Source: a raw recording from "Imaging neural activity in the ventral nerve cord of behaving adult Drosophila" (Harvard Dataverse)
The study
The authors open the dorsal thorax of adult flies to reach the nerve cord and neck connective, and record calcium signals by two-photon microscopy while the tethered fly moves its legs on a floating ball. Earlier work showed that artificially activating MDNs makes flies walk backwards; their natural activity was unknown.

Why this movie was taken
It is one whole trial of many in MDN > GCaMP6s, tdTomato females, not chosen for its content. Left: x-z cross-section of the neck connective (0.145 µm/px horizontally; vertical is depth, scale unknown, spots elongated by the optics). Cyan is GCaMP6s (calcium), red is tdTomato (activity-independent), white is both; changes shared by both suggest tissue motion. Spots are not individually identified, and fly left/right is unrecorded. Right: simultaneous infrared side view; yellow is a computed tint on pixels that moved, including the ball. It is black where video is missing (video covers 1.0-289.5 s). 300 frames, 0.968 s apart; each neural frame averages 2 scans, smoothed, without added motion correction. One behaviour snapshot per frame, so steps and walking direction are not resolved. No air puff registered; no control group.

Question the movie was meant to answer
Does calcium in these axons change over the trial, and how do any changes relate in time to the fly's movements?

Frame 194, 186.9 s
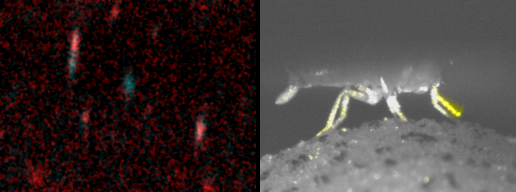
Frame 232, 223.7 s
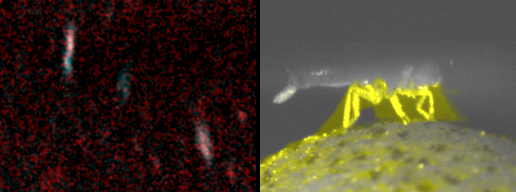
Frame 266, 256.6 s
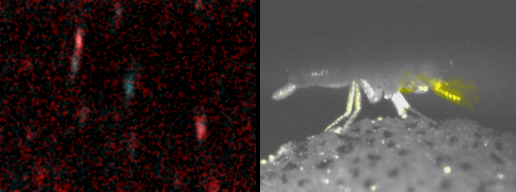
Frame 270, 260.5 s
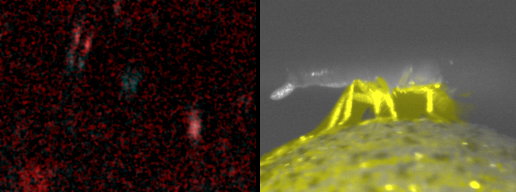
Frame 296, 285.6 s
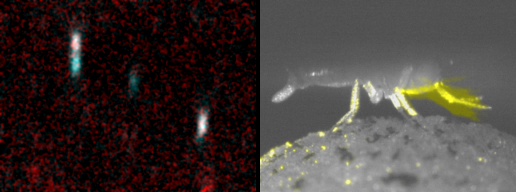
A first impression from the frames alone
MDN calcium climbs for seconds in a motionless fly before movement restarts. Per the notes, GCaMP6s rises about threefold over roughly 6 s from 212 s with every visible leg planted. It climbs again from 240 to 244 s, before legs or ball move. The frames at 214.9 and 239.2 s show single, straight GCaMP6s-rich profiles and an untinted fly. Decay of earlier calcium cannot give a climb, and displacement should be smallest here. A neuron known for driving backward walking would not obviously be expected to build activity without stepping. Guesses: sub-threshold drive, an active halt, preparation of a restart, or isometric pushing on the ball.

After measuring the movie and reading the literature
Moonwalker axon calcium rises during one motionless pause
In one of 21 pauses examined, calcium signal in a fly's "walk backwards" nerve fibres nearly doubled on both sides while the legs and ball stayed almost still, but other pauses do not show this, and the shape suits steady drive that began as the fly stopped, seen through a slow sensor, at least as well as a build-up towards restarting.

The decisive tests cannot be run here: walking direction, ball force, spikes and silencing are unavailable. Those that could be run speak against a general rule. A strong climb occurs in 1 of 21 still epochs, in one fly; the eight epochs in three other movies show none.

That one climb is real as a signal. From 212.0 to 217.8 s the legs are planted and the ball almost still, until a hind leg moves in the last frame. GCaMP rises 1.94-fold within the pause on both sides, and about threefold from the last moving frames; the ratio rises 1.61-fold. It is not unusual for this trial: a tenth of equal windows are as steep.

Could processing have made it? Each frame averages two scans over about a second, which cannot create a rise across several frames, and I found no smoothing between frames or duplicates. Contrast scaling does matter. Green clips increasingly towards the end. Unclipped pixels still give 1.87- to 1.94-fold, with tdTomato flat or falling, but peak at 215.9 s, so the climb lasts nearer four seconds than six. In the bright mask tdTomato rises 1.20-fold and the central profile 1.37-fold, so some change may be shared.

The second climb, 240-244 s, is mainly recovery after a dip, with little ratio change.

What does it mean? Seen: calcium signal rises while the fly stands. Inferred: drive to MDN continues after the stop. A brief pulse fits poorly. A step of drive beginning around the stop beats a ramp for time constants of 1.5 s or longer, with or without clipped pixels, but a ramp is slightly better at 1 s. The fastest falls suggest about 2.9 s. So build-up is disfavoured, not excluded. Averages before 26 restarts are low, although 6 rise somewhat. A backward step at the stop could also have started this transient; 6 of 27 stops have ratio jumps above 0.25.

The nearest work is the source paper, which reports MDN events before brief backward walking and says order cannot be established. What is left as new is a rise in a pause without visible stepping. Larval MDN arrest of forward crawling, adult Pair1 pausing and brake neurons overriding MDN-driven walking make an active halt or held retreat plausible, but none tests it here. I read passages, not whole papers, and could not see the figures.

Next: in all trials with the raw optic flow, count MDN rises at zero ball speed and measure direction either side.

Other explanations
1. Build-up or preparation before restart (about 12%). For: the step-v-ramp result depends on tau; 6 of 26 starts have a ratio increase of 0.1 or more in the last 2 s. Against: the 26-start average is low and falling, 0.88, 0.82, 0.79 in the last three pre-start frames (shuffle bound 0.92-0.93); signal rises after the start; unclipped pixels peak two frames before f226.
2. Brief unresolved backward step or stop manoeuvre with lagging calcium (about 18%). For: onset at the stop; 6 of 27 stops have a ratio jump above 0.25; source reports MDN events before backward episodes. Against: a short pulse cannot give the later rise unless its calcium is unusually slow.
3. Shared optical change as tissue settles (about 13% for the main part). For: tdTomato 1.20x and central 1.37x. Against: both bundles 1.9x; on unclipped flanks tdTomato is flat or falls. Red following green with like slope whether still or moving (0.207, 0.214) would suit bleed-through or shared gain, neither proven.
4. Isometric pushing or posture (about 7%). For: ball creep; MDN targets drive hindleg stance. Against: creep does not follow GCaMP over still frames (r=0.10; change r=0.04), and with head inferred to the right it is in the forward-walking sense. Force was not measured.

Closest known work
Nearest: PMC6197219 (opened in part): same line and dataset, MDN active before backward walking. Left as new: one motionless pause with a bilateral rise, separated from ball motion.
PMC7710706 (passages opened): MDN targets drive hindleg stance and swing; cites sustained MDN calcium during backward bouts. No standing-fly MDN recording in passages read.
PMC6097840 (passages opened): larval MDNs promote backward crawling and, through Pair1, arrest forward crawling; larval.
PMC8298091 (passages opened): adult Pair1 activation causes pausing; no natural MDN calcium in passages read.
PMC11446846 (passages opened): brake neurons suppress MDN-driven walking, so MDN drive without stepping is possible; artificial activation.
PMC9605690 (passages opened): a small fraction of descending neurons encode resting; MDN not singled out.
PMC13001486 (one passage opened): Inx8 knockdown flies pause on MDN activation; manipulation.

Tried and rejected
Not runnable here: backward or forward direction (optic-flow data absent; template score 0.56 at f227), ball force, muscle activity, spikes, MDN silencing, full trial set.
Came out against generality: 27 stops, average green falls from 1.11 in the first still frame to about 0.87, against 1.21 just before; dG/dt in still frames not higher (main -0.045, p=0.27). 26 starts, no pre-start rise.
Came out against a clean two-channel result: tdTomato and central profile both rise in f220-226. The first report called the central profile flat; that is withdrawn.
Fixed-box ROIs: tdTomato noisy, ratios unstable, replaced by tracked masks; green in the fixed boxes also rises (left 146 to 310, right 101 to 213).
Clipping: found, tested on unclipped pixels. 
No duplicated neural frames; background frame-to-frame correlation 0.018, so no sign of smoothing across frames.
Bleed-through test on the central profile not decisive.

